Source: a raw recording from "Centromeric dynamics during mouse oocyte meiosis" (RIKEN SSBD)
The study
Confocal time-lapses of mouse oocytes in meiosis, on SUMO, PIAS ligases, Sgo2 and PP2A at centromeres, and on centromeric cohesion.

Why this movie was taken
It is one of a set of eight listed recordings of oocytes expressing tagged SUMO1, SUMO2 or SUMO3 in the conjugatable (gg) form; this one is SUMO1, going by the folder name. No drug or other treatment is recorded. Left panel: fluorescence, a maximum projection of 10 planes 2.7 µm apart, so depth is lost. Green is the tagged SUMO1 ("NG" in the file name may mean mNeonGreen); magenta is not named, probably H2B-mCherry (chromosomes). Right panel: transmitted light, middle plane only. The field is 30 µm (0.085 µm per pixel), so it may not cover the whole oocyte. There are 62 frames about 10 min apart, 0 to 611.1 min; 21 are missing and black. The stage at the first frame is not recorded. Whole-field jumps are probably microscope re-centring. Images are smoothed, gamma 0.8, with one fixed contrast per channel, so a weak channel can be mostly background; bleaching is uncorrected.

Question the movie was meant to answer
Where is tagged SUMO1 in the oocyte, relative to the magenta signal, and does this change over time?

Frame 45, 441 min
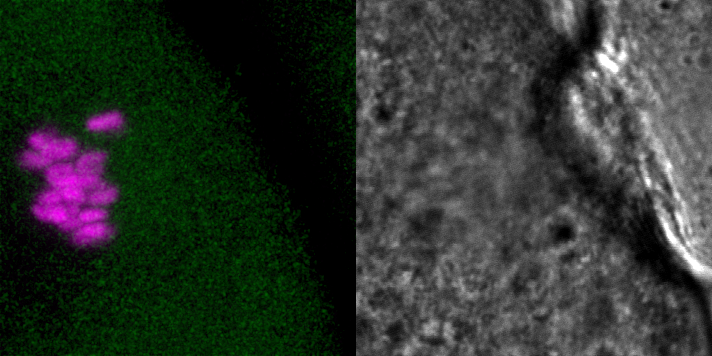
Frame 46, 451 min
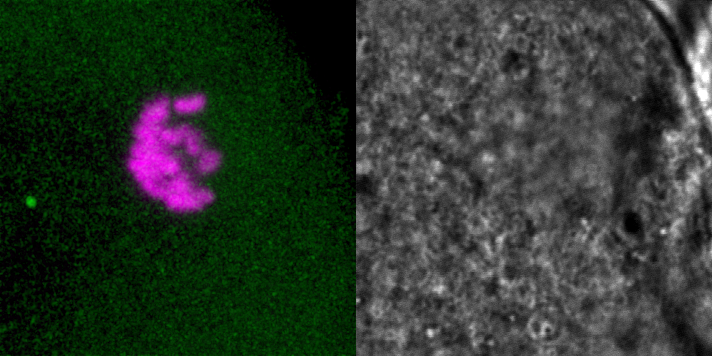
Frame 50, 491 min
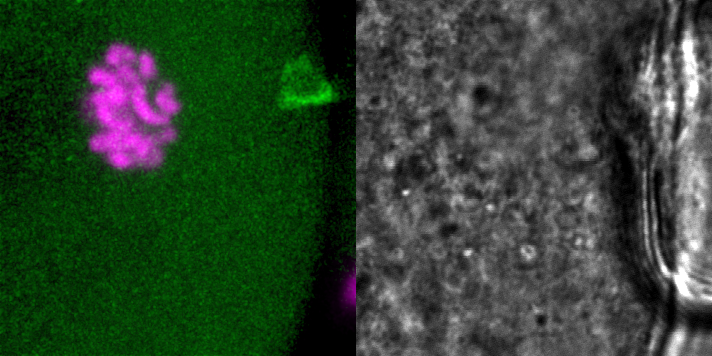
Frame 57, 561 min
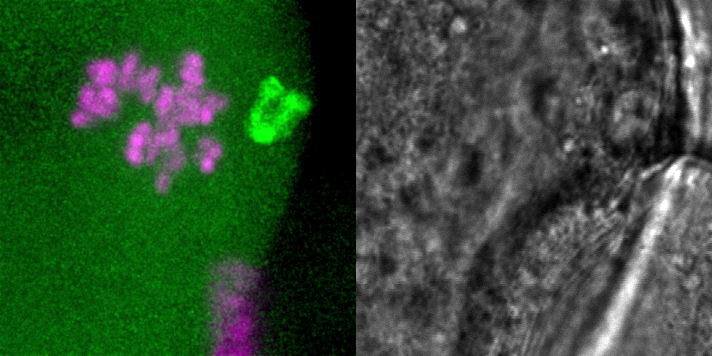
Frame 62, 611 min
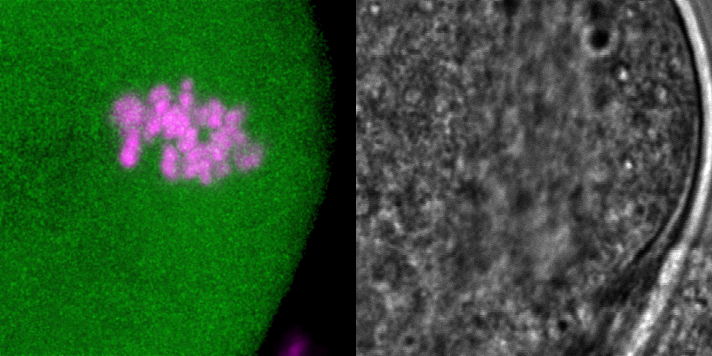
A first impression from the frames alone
A large cortical SUMO1 structure changes from wedge to closed shell to strip and is gone within about 110 min. Seen: an angular SUMO1 wedge is present at 481-491 min, a bright closed shell about 5.5 µm across at 561 min, a curved strip at 571 min, and nothing bright at 591 min. At 561 min a round body in transmitted light matches the shell. It has no H2B of its own and is the brightest SUMO1 structure after division. Established: mouse oocytes build a large capped meiotic midbody. Inference: it may be that midbody or its remnant. However, it lies off the line between the two chromosome sets, and its outline-like signal would also fit a SUMO1-coated membrane compartment, perhaps related to the earlier shells. The change from shell to strip within 10 min could be collapse or a flat shell turning edge-on.

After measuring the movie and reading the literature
SUMO briefly marks the egg's division site
In five of five mouse egg cells seen to complete their first division, tagged SUMO1, SUMO2 or SUMO3 later built up in one cup-, ring- or wedge-like body, up to about 5-7 micrometres across, near the border with the polar body; it is most likely the midbody left by the division, and in two or three of the cells the signal was seen to be lost within 30-40 minutes.

When a mouse oocyte finishes meiosis I it cuts off a small polar body and leaves a large midbody at the cut. No midbody or membrane marker was filmed here, so what follows on identity is inference.

Seen: in the main movie a SUMO1-bright body is a wedge at 480-490 min, larger at 510, a closed outline of 6.0 x 3.9 um at 560, a strip at 570, faint at 580 and absent from 590. The reader's description holds, except that it lies 10-17 um from the retained chromosomes and fades over about three frames. Its centre is dimmer than the rim but brighter than cytoplasm, and peaks are clipped.

It repeats. A body of this kind is seen in 5 of 5 dividing oocytes: SUMO1 in L5, L6 and L1, SUMO2 in L9, SUMO3 in L21, the last in one frame only. L2 shows no division and no such body. In L1 and L6 it starts as a thin band 30-40 min after the sets are seen apart. Later it is a cone, cup or ring, or a round disc with core and rim in L21.

Site and form fit the published meiotic midbody, whose MKLP1 cap is complete one hour after anaphase I onset. I put the midbody at about 80%. Several measurements go against it. The body is 8-12 um off the line between the chromosome sets in L5 and L9. It can outlast the published cap: that is gone by 2:20 h, whereas the L9 body is present at 150-210 min. Endogenous SUMO-2/3 was reported on chromosomes only at anaphase I. A membrane store or an overexpression aggregate remains possible.

Loss is less secure than presence. It is seen with the site judged in view in L5 and L9, and probably L1; L6 and L21 cannot test it. My registration check failed. Maximum projection cannot create the body, but it cannot separate shell from ring or cup, and rotation or depth drift is not excluded.

What is left as new beside PMC10654508 is SUMO at this structure and its loss while MKLP1 reportedly remains. The source text was unavailable and its Figure 1E may show this; the 2010 oocyte SUMO paper could not be read. I score it as a probable new component of a known structure. Decisive test: endogenous SUMO with MKLP1 and tubulin from anaphase I to metaphase II, full depth, with a non-conjugatable SUMO control.

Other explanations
1. SUMO-coated membrane compartment (annulate lamellae/ER, RanGAP1-SUMO1), about 10%. For: outline shape, off-axis place, earlier small SUMO1 rings, SUMO1-RanGAP1 on annulate lamellae in somatic cells (abstract only). Against: a single large body per dividing oocyte near the division border, and also with SUMO2 and SUMO3 (one oocyte each).
2. Aggregate of overexpressed tagged SUMO or debris, about 8%. For: the probe is exogenous and L5 cytoplasmic green rises about 4-fold from 440 to 610 min (0.079 to 0.325). Against: repeated place and stage, structure, and loss while cytoplasmic green keeps rising. Overexpression may still exaggerate a natural site.
3. Polar-body micronucleus or lagging chromosome, about 2%. Against: no H2B of its own.

About the LOSS only: rotation, depth drift or leaving the field, about 25%. For: 27 um of depth does not cover the cell, re-centring follows chromosomes, and my registration check failed. Against: L5 fades over three frames and L9 falls from 11.1 to 5.2 times cytoplasm before vanishing, with the border still in view.

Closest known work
PMC10654508 (opened), the nearest: mouse oocyte meiotic midbody with ring and transient cap; MKLP1-GFP cap formed by 1:00 h and gone by 2:20 h, remnant persists. Same site and cup/ring form, roughly similar timing. Left as new: tagged SUMO1/2/3 there, and a SUMO signal that ends while the MKLP1 remnant is reported to stay. A search of this paper for SUMO returned no SUMO passage.
PMC11496499 (opened): endogenous SUMO-2/3 at anaphase I on chromosomes only, not with Aurora B at the midzone; this goes against a natural SUMO2/3 midzone pool, though the passages read do not describe telophase.
PMC4616058 (opened): SENP3 between separating chromosomes at anaphase/telophase I.
PMC13689505 (opened): review of midbody remnants; no SUMO passage found.
PMC9194678 (opened): PML and SUMO gather around meiotic chromosomes.
PMC4671610 (abstract only): SUMO1-RanGAP1 at annulate lamellae, somatic cells.
PMC3322456 (Wang et al. 2010, SUMO in mouse oocytes): not available, so an earlier report of SUMO at telophase I is not excluded.

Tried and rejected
Following the body's site into the loss frames by transmitted-light registration failed: shifts were implausible (e.g. +40 px in L1) and the L9 site fell where green was 0. It is not used as evidence; the in-field judgement rests on chromosome and border positions in whole frames and is weakest for L1. I withdraw two statements of my first draft: that loss was shown in field in three oocytes, and that timing matched the published cap closely. L6 intensity is not used because the body is cut by the image edge. L2 is only a weak negative: undivided and dim. The thresholding of a check misses the faint f59 strip and L1 f47 and L6 f50 bands that are visible by eye or in checks.

